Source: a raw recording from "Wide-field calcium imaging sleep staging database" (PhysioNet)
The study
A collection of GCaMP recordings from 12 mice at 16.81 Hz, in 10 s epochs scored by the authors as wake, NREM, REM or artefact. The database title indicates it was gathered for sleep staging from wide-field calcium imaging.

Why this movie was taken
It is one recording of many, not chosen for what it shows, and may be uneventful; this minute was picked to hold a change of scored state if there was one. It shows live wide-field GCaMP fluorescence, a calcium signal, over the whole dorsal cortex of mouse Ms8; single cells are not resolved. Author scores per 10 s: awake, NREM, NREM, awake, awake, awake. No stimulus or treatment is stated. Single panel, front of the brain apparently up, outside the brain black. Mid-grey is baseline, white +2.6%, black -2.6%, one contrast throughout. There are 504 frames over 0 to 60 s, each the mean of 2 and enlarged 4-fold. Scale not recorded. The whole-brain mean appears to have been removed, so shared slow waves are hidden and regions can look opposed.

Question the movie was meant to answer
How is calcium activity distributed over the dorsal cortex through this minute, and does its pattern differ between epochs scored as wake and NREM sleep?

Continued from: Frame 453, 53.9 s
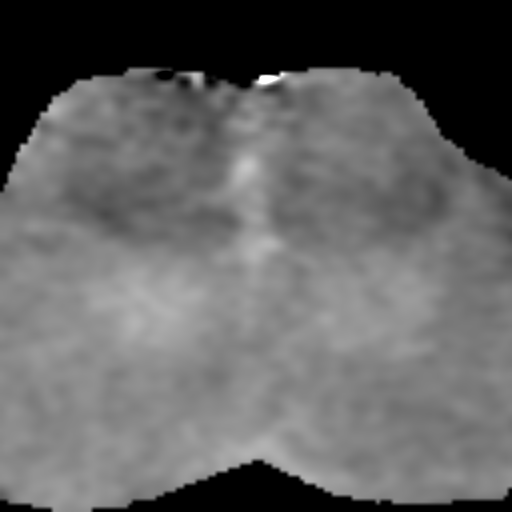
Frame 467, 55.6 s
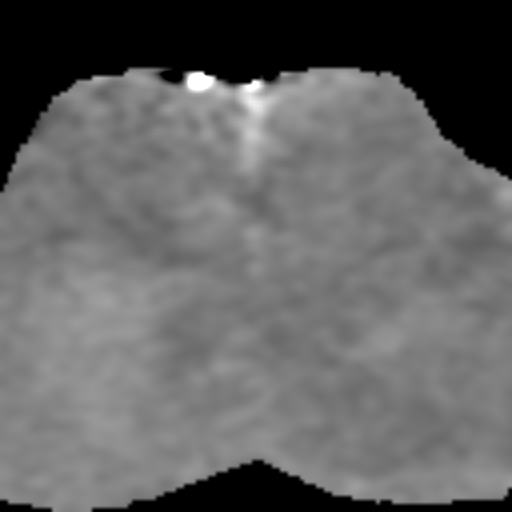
The awake cortex lets its frontal low dissolve first, while central cortex, probably limb somatosensory, holds its activity longer and becomes more one-sided. The low over frontal, probably motor, cortex weakens from 54.2 s and is faint by 55.0 s. The left central rise meanwhile condenses into a compact patch, clearest at 54.5 to 54.8 s, and fades by 55.3 s, leaving a diffuse left lateral-to-posterior rise at 55.6 s. Its right partner weakens sooner, and medial central cortex sinks slightly from 54.8 s.

Subtracting one brain-wide mean cannot make a compact patch stand out from its neighbours, so its outlasting the frontal low favours continued local firing on the left, followed by a decline over about half a second that suits GCaMP releasing calcium. Loose callosal coupling could let the right side quiet earlier; local blood remains possible.

The bright sinus retreats to its anterior end by 54.5 s and briefly re-extends at 55.3 s without a matching cortical change, so it probably reflects blood or movement.

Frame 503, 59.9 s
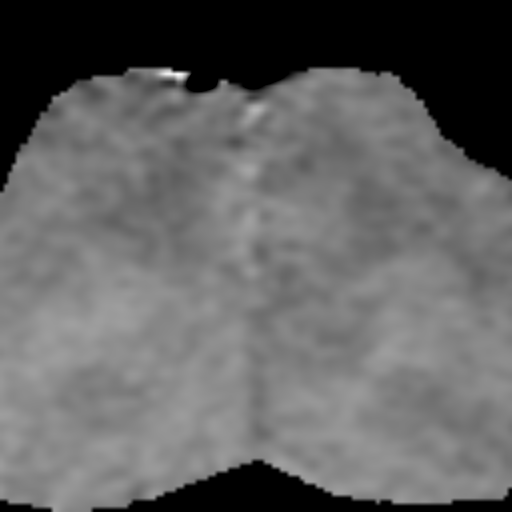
The awake cortex reactivates its left central patch, probably limb somatosensory, then shifts to a posterior bias shared by both hemispheres. The patch returns to about 0.6% by 56.3 s with a weaker right partner, rises again near 56.9 and 57.5 s, and is still present at 58.6 s, so the fading at 55.3 s was a pause. Repeated firing of the same local population, loosely matched across the callosum, probably explains this.

From 58.8 s anterolateral, probably sensorimotor, cortex sinks, and by 59.2 s it lies well below the brain-wide mean on both sides, by about 0.6% on the right, while posterior cortex rises within about 0.2 s to 0.5 to 0.6% in both hemispheres. Medial frontal cortex is spared at first and joins the low from 59.3 s. The posterior rise dips and peaks again near 59.6 s, most on the right, and the frontal and anterolateral lows are weaker by 59.9 s. Shared thalamic or callosal drive could pair these changes, though mean subtraction probably deepens the lows and local blood may contribute. The anterior sinus brightness breaks up earlier, by 57.7 s, without a matching cortical switch.

Across the minute, similar patterns recur in both scored states, so these maps do not separate wake from NREM; any shared slow wave was subtracted.

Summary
In the dorsal cortex, neurons raise calcium when they fire, and GCaMP reports the pooled result. Callosal and thalamic connections probably link matching areas, so most patterns here were roughly bilateral, weak (mostly under 1%) and lasted from about 0.2 s to a few seconds. In scored wake, central-to-parietal lows (0.0 s) recovered in steps by 5.4 s. Scored NREM (10 to 30 s) brought right frontal pulses (11.0, 11.3 s), paired posterior pulses (13.7, 14.3 s), a movement-like episode (17.4 to 18.5 s), a front-to-back reversal (21.4 to 23.4 s) and diverging hemispheres (26.4 s). Just after waking was scored at 30 s, both frontal areas dipped (30.5 s). Paired frontal (32.1 to 32.9 s) and central rises (33 to 34, 37.2 s) followed, then low-frontal, higher-central patterns (39.5, 45.3 and 53.9 s), a posterior rise at 50.3 s, right frontal rises at 51.2 and 52.7 s, and a final posterior bias with anterolateral lows (59.2 s), weaker by 59.9 s. Beneath these events the balance drifted one way: central-to-parietal cortex averaged 0.5% below frontal cortex in the first 10 s and 0.2% above it in the last. The sagittal sinus often changed independently, probably through blood volume or brain movement.

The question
The movie answers this partly. Relative calcium activity is distributed in weak, changing contrasts, mainly front to back or medial to lateral, usually paired but sometimes one-sided. No map belongs to one state: low-frontal, higher-central patterns occurred at 21.6 s (NREM), 39.5, 45.3 and 53.9 s (wake); lows beside the midline at 20.0 s (NREM) and 37.8 s (wake); posterior rises at 13.7 s (NREM), 50.3 and 59.2 s (wake). The map did not switch at 10 s; the quick frontal dip after 30 s resembled an earlier NREM one. Regional fluctuations at 0.5 to 4 Hz were slightly larger in NREM (0.10 to 0.11% per epoch) than wake (0.08 to 0.11%), but the ranges overlap and movement adds to them. In a recording of another mouse, NREM exceeded wake clearly (0.16 to 0.20 against about 0.14%); in a second recording of this mouse it did not. This does not mean the states are alike: shared slow waves were subtracted, scores cover 10 s, and this is one minute.

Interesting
1. A compact right frontal patch, probably motor cortex, recurred in scored NREM (11.0, 11.3, 25.6 s) and wake (50.1, 51.2, 52.7 s), with a weaker or absent left match. One local population may be repeatedly engaged. I am fairly sure of the recurrence, but unsure of its cause. Whisker and limb video, with frontal electrodes, could separate movement from sleep-related firing.

2. A left central patch, probably limb somatosensory, outlasted the frontal low at 54.5 to 54.8 s and returned repeatedly from 56.3 to 58.6 s. This suggests repeated local firing with loose callosal coupling. I am moderately sure it is local, less sure it is neuronal. Checking the haemodynamic correction and limb-stimulus mapping would test it.

3. Thin mirrored crescents behind frontal cortex were bright at 17.5 s, with the edge of the brain flashing, and dark near 51.2 s. They probably mark the coronal suture or vessels under it, so part of the sharp front-to-back border may be movement or optics. The sinus, bright at 0.0 s, mostly dark from 17 to 50 s and bright again at 53.8 s, also varied without matching cortical change. Restoring the mean, recording reflectance and tracking brain motion would separate these from calcium.

